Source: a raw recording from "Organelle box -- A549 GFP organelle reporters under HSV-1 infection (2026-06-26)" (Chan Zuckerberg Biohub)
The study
Live A549 human lung adenocarcinoma cells, each well carrying one GFP-tagged organelle marker, were left uninfected or infected with mCherry-tagged herpes simplex virus 1 at MOI 3 and imaged on a spinning-disk confocal. The collection allows organelle markers to be followed with and without infection.

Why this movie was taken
It is one field of the uninfected control, well A4, for the ACTB marker (9 control fields, 32 infected fields). Top left: GFP-tagged ACTB, marking the actin cytoskeleton, as a maximum projection that may not span the cells' whole depth. Top right: label-free phase reconstructed from brightfield, one plane. Bottom left: the virus's mCherry channel, one plane; no virus was added to this well. Bottom right: Hoechst (DNA), one plane. There are 7 frames, at 0, 3, 6, 9, 12, 15 and 18 h after virus was added to the infected wells; 0.352 µm per pixel. Cells can move, divide or detach unseen between frames. Fluorescence is shown with gamma 0.7 and fixed contrast, and the brightest parts can saturate. Bleaching, drift and focus are uncorrected. Fields of one well may overlap and are not independent replicates. Nobody chose this recording for what it shows, so it may be uneventful.

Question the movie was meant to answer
Without virus, what do the GFP-ACTB signal, cell shape and nuclei look like over 18 h, as a baseline for the infected wells?

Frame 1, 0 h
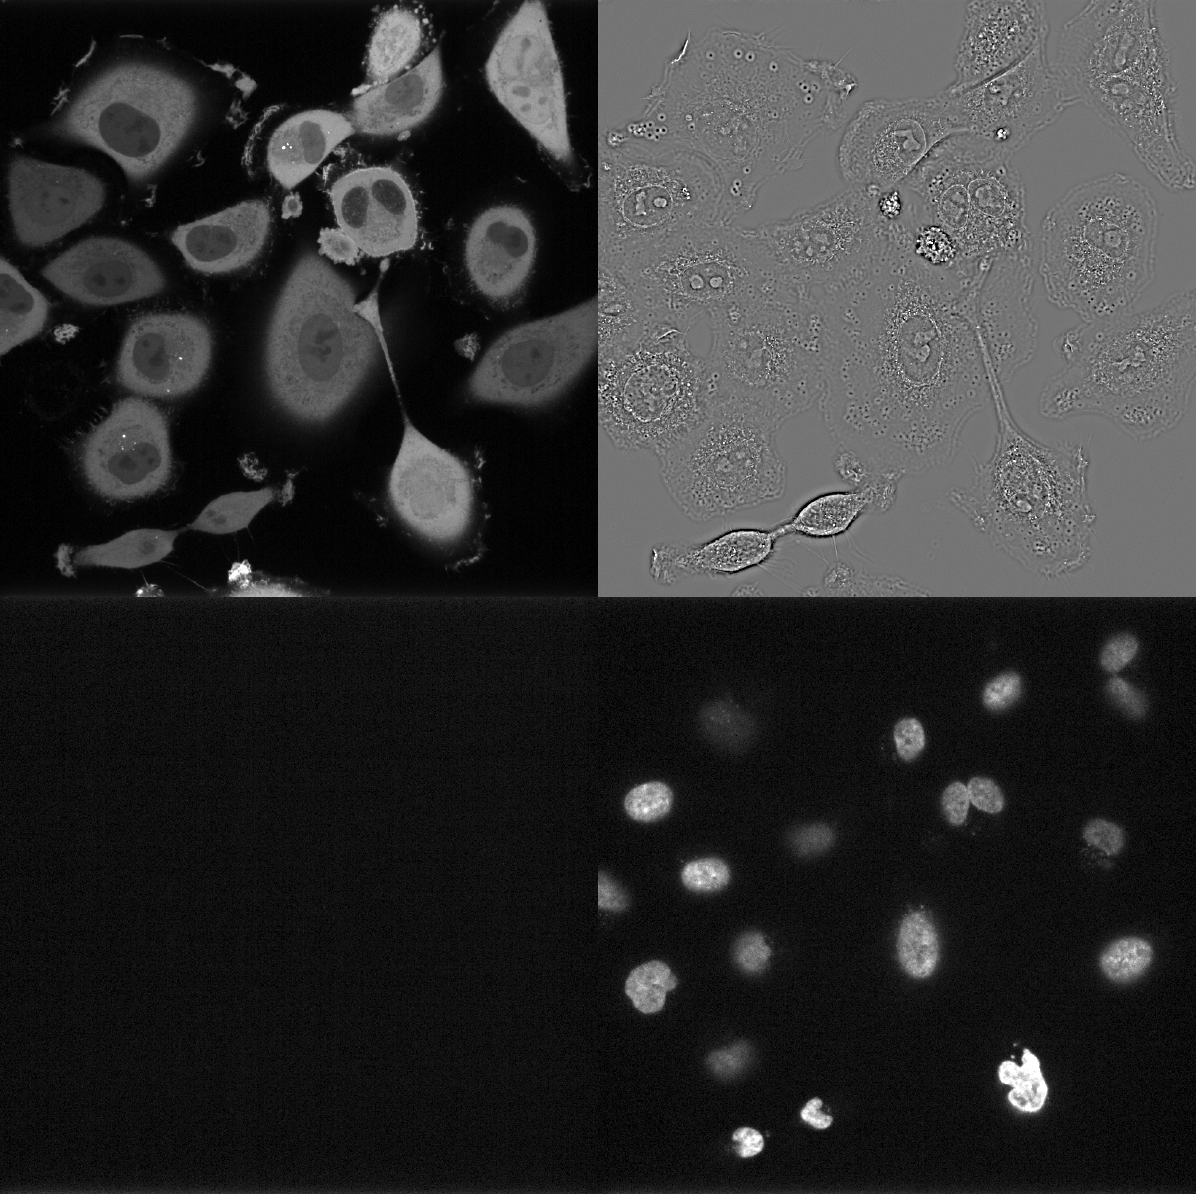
These are A549 lung epithelial cells whose shape depends on actin shuttling between a soluble monomer pool and filaments, which push out lamellipodia and ruffles, support the cortex and, with myosin, pull in the rear and divide the cell. GFP-ACTB reports both forms. Other work shows that HSV-1 rounds cells and remodels actin and nuclei; this virus-free well shows what the cells do anyway.

At 0 h the cells are sparse and mostly well spread. GFP-ACTB is largely diffuse in the cytoplasm and weaker in most nuclei, as expected of a large monomer pool, with filament-rich ruffles and fine spikes at the margins. Stress fibres are not evident, but phase shows thin lamellae reaching well beyond the GFP-bright bodies, so the projection may miss the basal layer. Expression varies between cells, and a few hold bright cytoplasmic puncta, perhaps actin aggregates or actin on vesicles.

Two slender cells joined by a thin bridge, with small, bright nuclei, are probably daughters finishing cytokinesis. Two cells, one central and one near the upper right edge, have two nuclei each, consistent with earlier failed divisions. Another trails a long, actin-containing process, probably a rear that has not retracted, and its lobed, intensely Hoechst-bright nucleus is abnormal even without virus. A GFP-bright, granular body near the top shows no nucleus, and two small granular bodies lie by the central binucleate cell, so dying cells or fragments are already present. The mCherry channel is blank, as expected.

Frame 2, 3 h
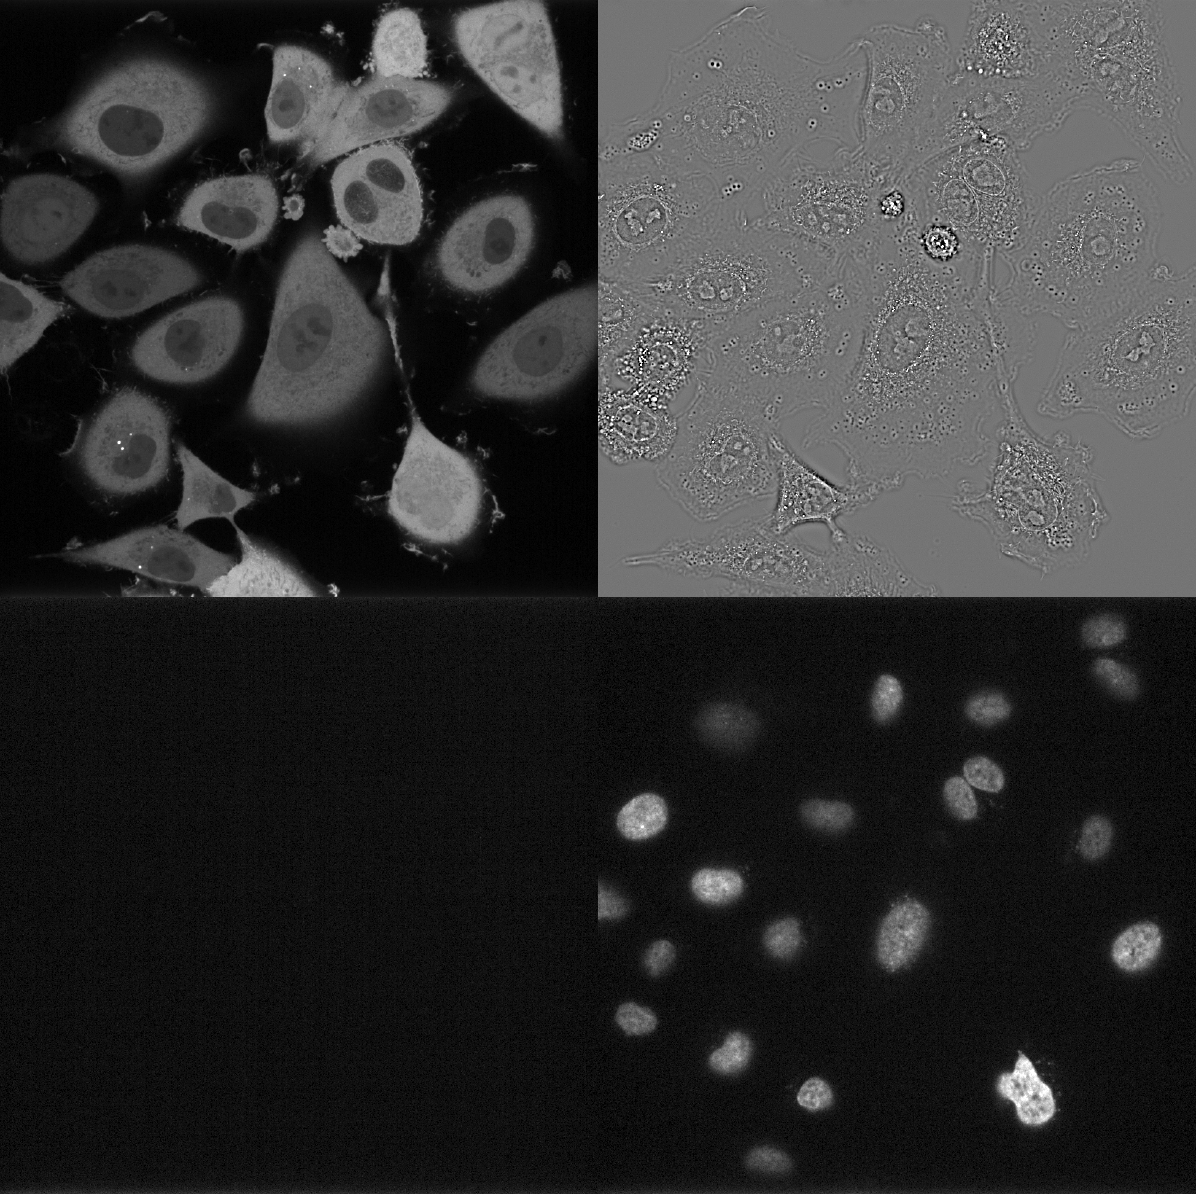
Over these 3 h the uninfected cells keep dividing, spreading and crawling. The bridged pair now looks like two separate daughters, supporting the cytokinesis reading. Their direct bridge is no longer evident, one has spread into a triangle and the other has flattened, and their nuclei are larger and less Hoechst-bright, consistent with chromatin decondensing after mitosis. The triangular daughter now touches the GFP-bright cell that has moved into view.

A second division was completed by a cell with almost no GFP-ACTB: its single large, coarse nucleus has been replaced by two smaller ones in adjacent, rounded, granular cells. It was probably entering mitosis at 0 h.

Elsewhere, the nuclei of two cells moved about 12 and 16 µm as those cells elongated, and the large central cell became more angular, probably through protrusion and contraction. Both binucleate cells stay undivided, and the trailing process and lobed nucleus persist, so neither was a momentary state. GFP-ACTB remains mainly diffuse, and mCherry blank.

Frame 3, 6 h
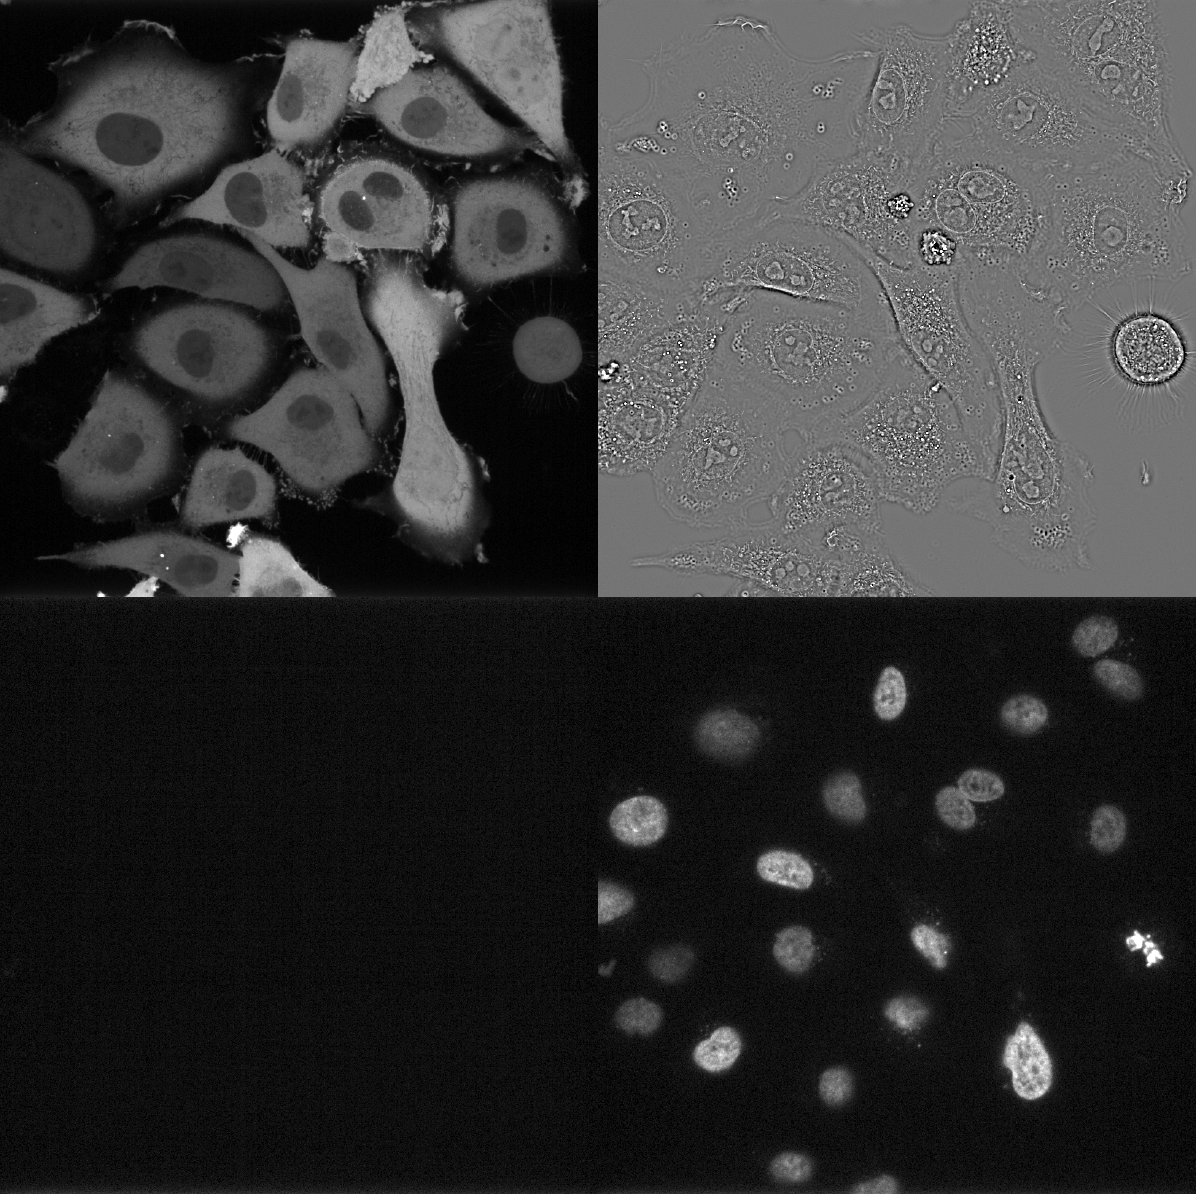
Mitosis continues in the uninfected culture. The large central cell has completed a division within these 3 h: its single big nucleus is replaced by two smaller ones in adjacent cells of similar GFP-ACTB brightness, already spread again.

A second cell, flat at 3 h, has rounded into a smooth sphere anchored by radiating retraction fibres. Its DNA is condensed into bright clumps and GFP-ACTB no longer outlines a nucleus, so the envelope has probably broken down. This looks like prometaphase; the scattered clumps could mean abnormal alignment, and the lack of blebbing argues against apoptosis. Rounding alone is therefore not a sign of infection.

The cell with the thin process has widened it into a thick arm with lengthwise filaments and ruffles at its end. That weakens my unretracted-rear reading: the process was probably reused as a protrusion. Its nucleus is now smoother, so the lobing was not fixed.

The triangular daughter has spread, both binucleate cells persist, and mCherry remains blank.

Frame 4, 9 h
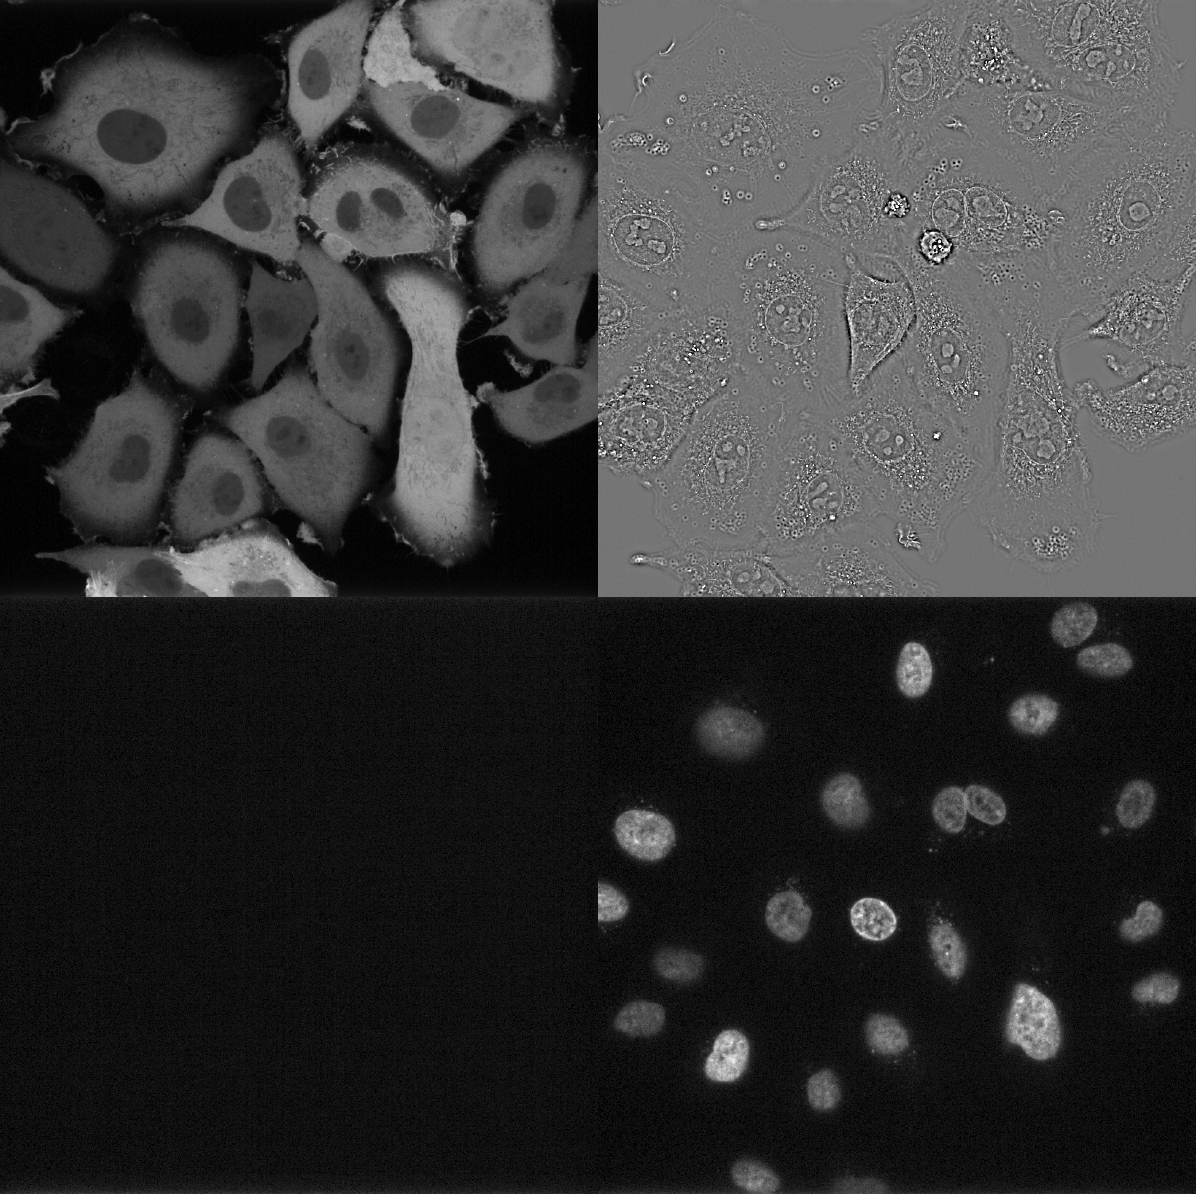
The mitotic cell seen at 6 h has finished dividing. In place of the sphere and its condensed DNA are two smaller, adjacent cells with similar GFP-ACTB levels, already spread and bearing fine protrusions, and GFP-ACTB is again weaker over their nuclei, so the envelopes have re-formed. This supports the prometaphase reading and shows that the scattered chromosomes did not block division; one daughter's nucleus is indented, which could be normal post-mitotic reshaping or mild missegregation.

The dim, elongated cell left of centre appears to have squeezed between neighbours, its nucleus shifting about 34 µm. It is now compact and thick-edged in phase, with a smaller, rounder, Hoechst-bright nucleus that barely excludes GFP-ACTB. It may be approaching mitosis, but retraction and extra thickness alone could explain this; the weak exclusion itself is not new, being similar at 3 and 6 h.

The GFP-bright cell has broadened its arm and moved its nucleus about 14 µm toward it, strengthening the protrusion reading. Both binucleate cells persist and mCherry stays blank.

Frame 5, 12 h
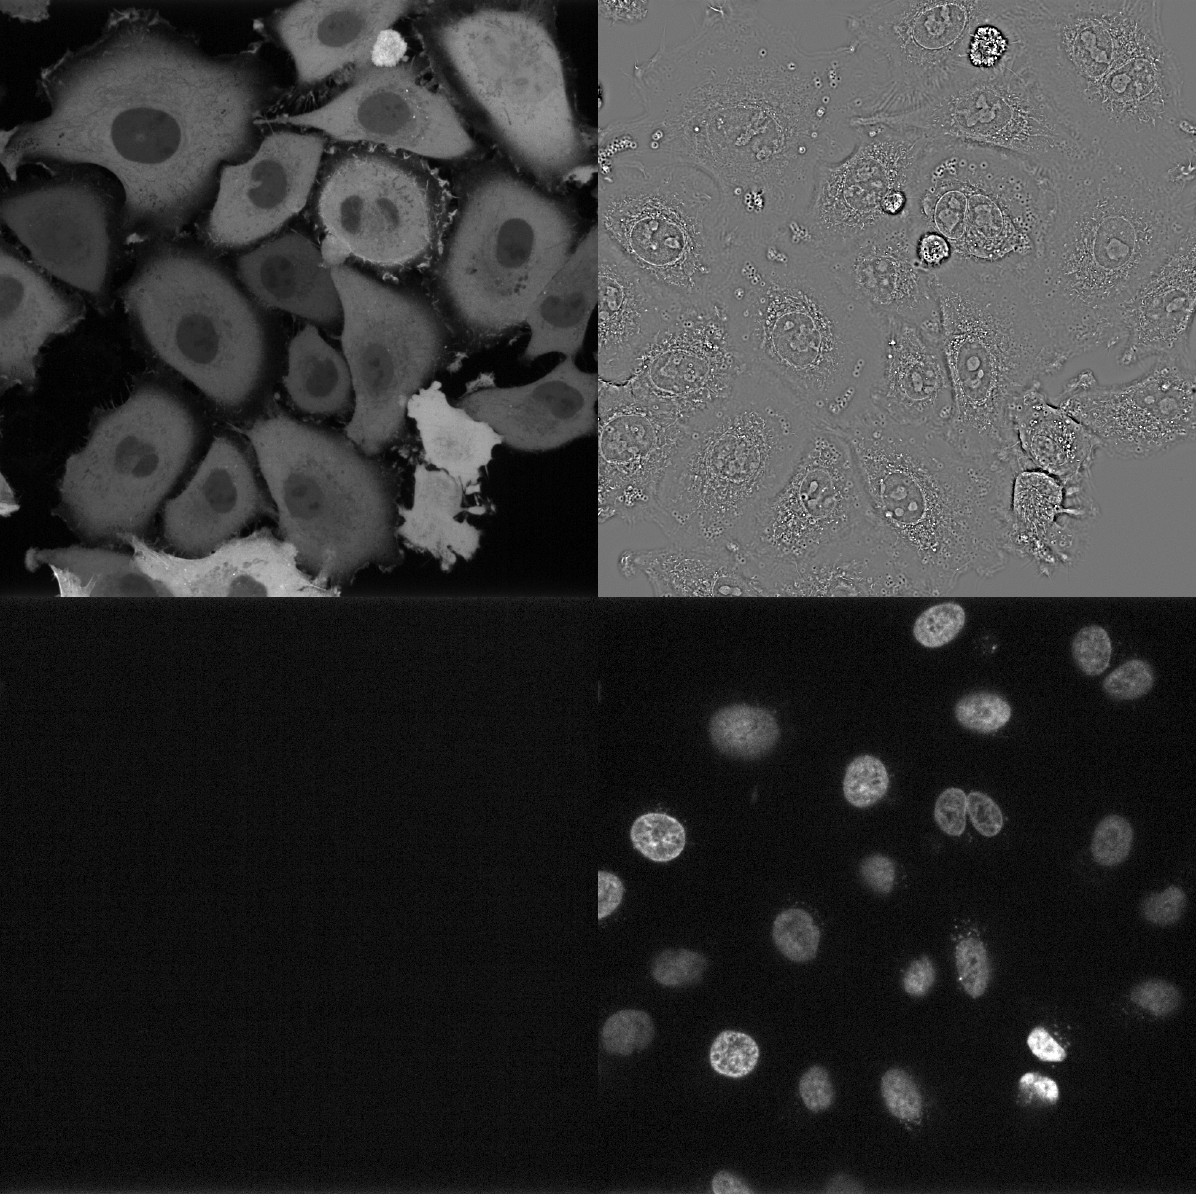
Two more uninfected cells have apparently divided. The dim, compact cell suspected of approaching mitosis at 9 h is replaced by two dim neighbours with smaller nuclei, supporting that reading. They have already flattened, and GFP-ACTB is again weaker over their nuclei.

The GFP-bright cell with the broad arm, whose large nucleus was once lobed, is now two compact, equally bright cells. Their thick phase edges, ragged actin-rich margins and small, intensely Hoechst-bright nuclei suggest they left mitosis recently and are only starting to respread. Its growth and large nucleus were therefore compatible with division. The irregular DNA leaves missegregation or early death possible, and whether the daughters respread would test this.

The body of the central binucleate cell has become rounder, with many actin spikes at its rim, but in phase it lacks the thick edge of a mitotic sphere, and both nuclei keep intact outlines and nucleoli. It is retracting in interphase, not yet rounding for mitosis. Near the top, the GFP-bright granular body, which spread ragged processes at 6 to 9 h but never showed a nucleus, has collapsed into a small sphere with only faint Hoechst specks. It is probably a cell fragment or the remains of a dying cell. Without virus, mCherry stays blank, so such loss is part of the baseline.

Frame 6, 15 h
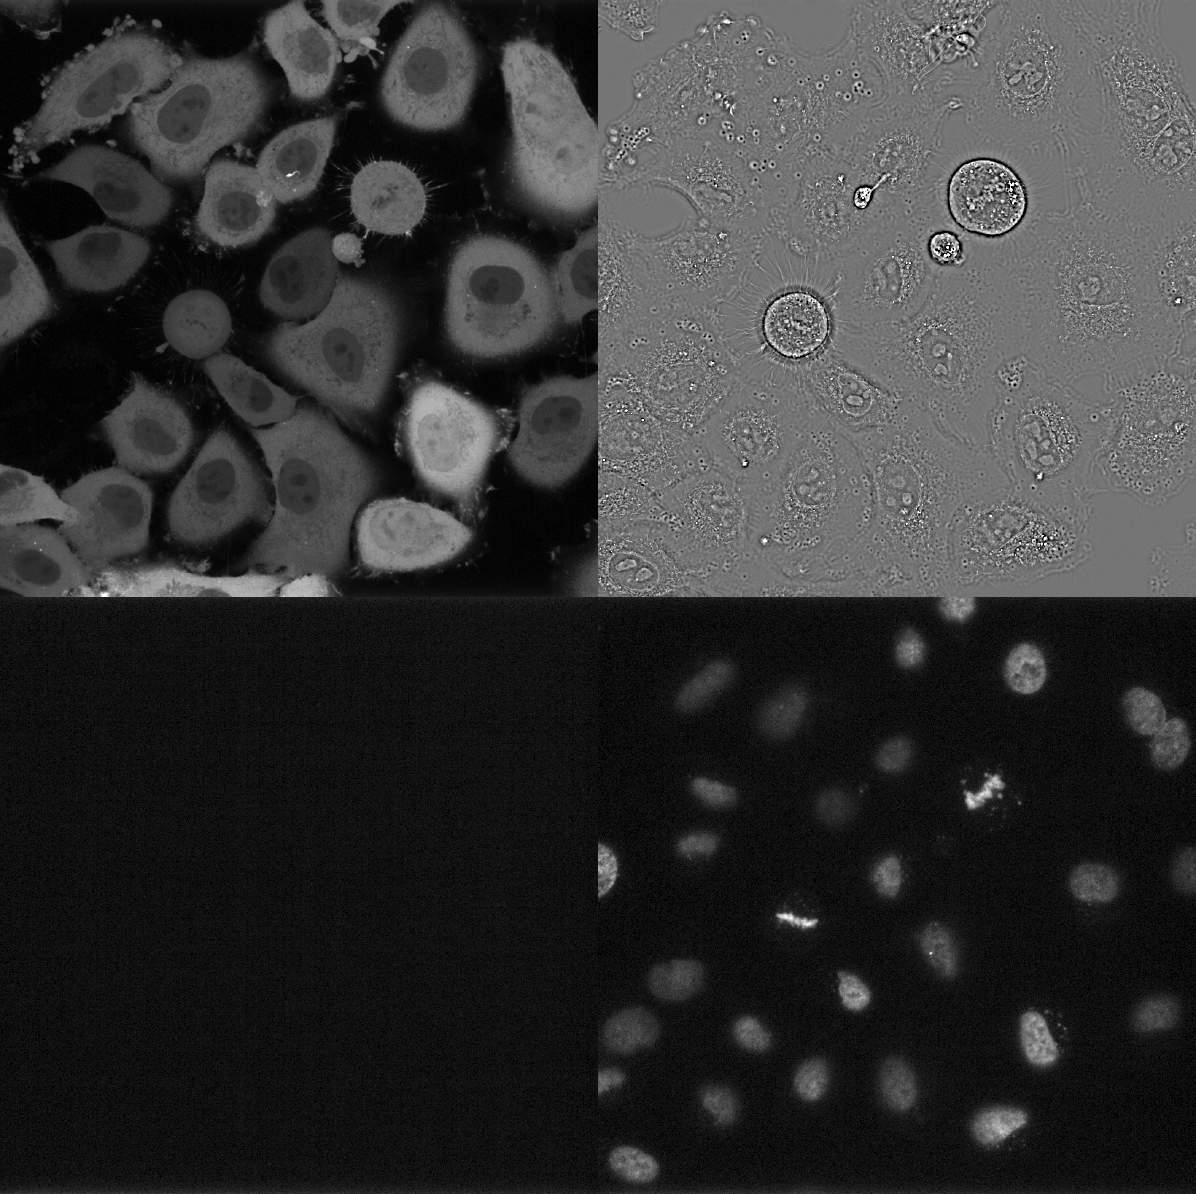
Mitosis has come in a burst, and the central binucleate cell has entered it. Beside the same small GFP-bright body there is now one sphere with retraction fibres and a single zigzag mass of condensed chromosomes, suggesting its two chromosome sets mixed after envelope breakdown. The bent mass could mean incomplete alignment or a multipolar spindle. Its nuclei and nucleoli were intact at 12 h, so it rounded and lost both envelopes within these 3 h.

A flat neighbour has also rounded, and its chromosomes form a thin, straight plate, typical of metaphase seen edge-on. GFP-ACTB stays diffuse in both spheres.

Three cells whose nuclei were coarse and Hoechst-bright at 12 h, probably late G2 or prophase, are each replaced by adjacent pairs with smaller nuclei. The large upper-left cell has probably divided too, and so has a cell at the top edge, although one daughter's nucleus is cut by the field boundary. Against that daughter, GFP-bright blebs and strands have replaced the granular sphere, which has probably broken up.

Both GFP-bright daughters have respread with larger, less condensed nuclei, which argues against early death, though missegregation remains possible. The mCherry channel stays blank.

